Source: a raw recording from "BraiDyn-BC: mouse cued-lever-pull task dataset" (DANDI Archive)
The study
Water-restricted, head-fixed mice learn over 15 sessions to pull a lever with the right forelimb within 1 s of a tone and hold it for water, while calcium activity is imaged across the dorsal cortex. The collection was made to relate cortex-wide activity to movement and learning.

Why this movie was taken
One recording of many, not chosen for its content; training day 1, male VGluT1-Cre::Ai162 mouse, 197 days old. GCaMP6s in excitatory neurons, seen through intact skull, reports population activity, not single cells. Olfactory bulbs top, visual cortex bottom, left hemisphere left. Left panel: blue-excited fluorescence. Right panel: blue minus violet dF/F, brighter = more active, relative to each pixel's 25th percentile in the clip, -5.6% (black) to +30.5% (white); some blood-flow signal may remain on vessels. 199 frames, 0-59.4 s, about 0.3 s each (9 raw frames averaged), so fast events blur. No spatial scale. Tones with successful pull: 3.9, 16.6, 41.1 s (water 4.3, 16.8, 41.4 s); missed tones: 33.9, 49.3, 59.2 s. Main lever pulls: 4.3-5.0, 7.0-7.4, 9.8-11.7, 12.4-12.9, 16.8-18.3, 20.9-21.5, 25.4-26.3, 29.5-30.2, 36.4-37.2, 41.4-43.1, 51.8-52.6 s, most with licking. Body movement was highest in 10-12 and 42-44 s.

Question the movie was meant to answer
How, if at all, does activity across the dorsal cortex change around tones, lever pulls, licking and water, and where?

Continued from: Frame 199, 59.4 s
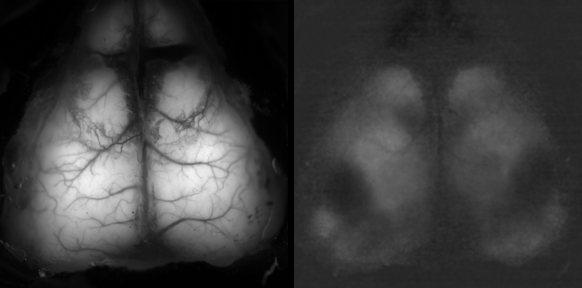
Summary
The excitatory neurons of both hemispheres alternate between quiet and broad, nearly symmetric waves, shared probably through thalamic, callosal and corticocortical links. GCaMP6s reports their pooled calcium and stretches each response. In most waves, frontal motor cortex rises first, then weakens as limb-trunk somatosensory cortex, outer visual cortex and often the olfactory bulbs take over. This fits preparation followed by sensory feedback and arousal.

The order appears around uncued pulls (9.3-10.2, 20.7-21.6, 24.0-26.4, 36.0-37.2, 54.9-56.1 s) and rewarded pulls (15.0-18.0, 40.8-42.6 s). Responses are not fixed: the 12.4 s pull had no frontal rise. Rebounds at 22.5 and 45.9 s followed brief extra pulls (22.1, 45.5 s). Limb-trunk activity stayed intense past the main 41.4 s pull, during further short pulls and strong body movement. Quiet usually returned within about a second, with frontal and lateral cortex falling lowest (27.6, 46.5 s). Blood-volume changes may deepen these lows.

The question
The movie answers partly. Pulls reliably accompany bilateral limb-trunk and outer visual activity (26.4, 37.2, 42.6, 52.5 s). Across 2 s bins, limb-trunk signal follows body movement (correlation 0.84) and frontal signal does not (-0.12). Frontal cortex is up before some pulls (16.5, 25.2, 36.0, 51.6 s), but for others (7.0, 9.8, 20.9, 55.0 s) it rises only just before or with the pull, and before the 41.1 s tone it faded early. A 0.3 s pull drew as strong a limb-trunk response as a long one (56.1 s), so whole-body movement fits better than the lever. In resting recordings of this mouse from later days, without tones or water, frontal cortex also precedes limb-trunk cortex around several lever movements.

Tones produce no clear separate step (16.8, 41.4 s). Frontal activity precedes the missed tones (33.6, 48.6, 58.8 s), although a small response could be hidden. Water is unnecessary, and its effect cannot be separated from licking and pulling. Limb-trunk responses occur without lick contacts (7.5, 22.5 s). One session shows nothing about learning.

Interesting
1. Lateral patches, possibly whisker cortex, stand out with frontal cortex (33.9, 40.8, 47.1 s) but become relative pockets when limb-trunk cortex is intense (42.6 s). They stay above baseline then, so they are less driven, not silent; scattered light may add. Whisking may have separate drive. The changing contrast is fairly certain; its identity and cause are not. Whisker video, area mapping and whisker trimming would test this.

2. Visual or limb-trunk cortex can sink while frontal cortex is active (35.1, 36.0, 50.4 s). Preparation may suppress these areas, or the mouse may simply be still: body movement was low then. The blue-excited fluorescence itself falls, so the drop is not only a product of the blood-flow subtraction. Suppression remains a guess. Interneuron imaging and frontal silencing could separate these.

3. Posterior midline cortex, probably retrosplenial, brightens from quiet with or before frontal cortex (15.0, 20.1, 54.9, 58.2 s). It could help start waves. I am unsure: there are few examples, and a large vessel lies there. Faster imaging, two-photon recording and optogenetic silencing of this area would test it.

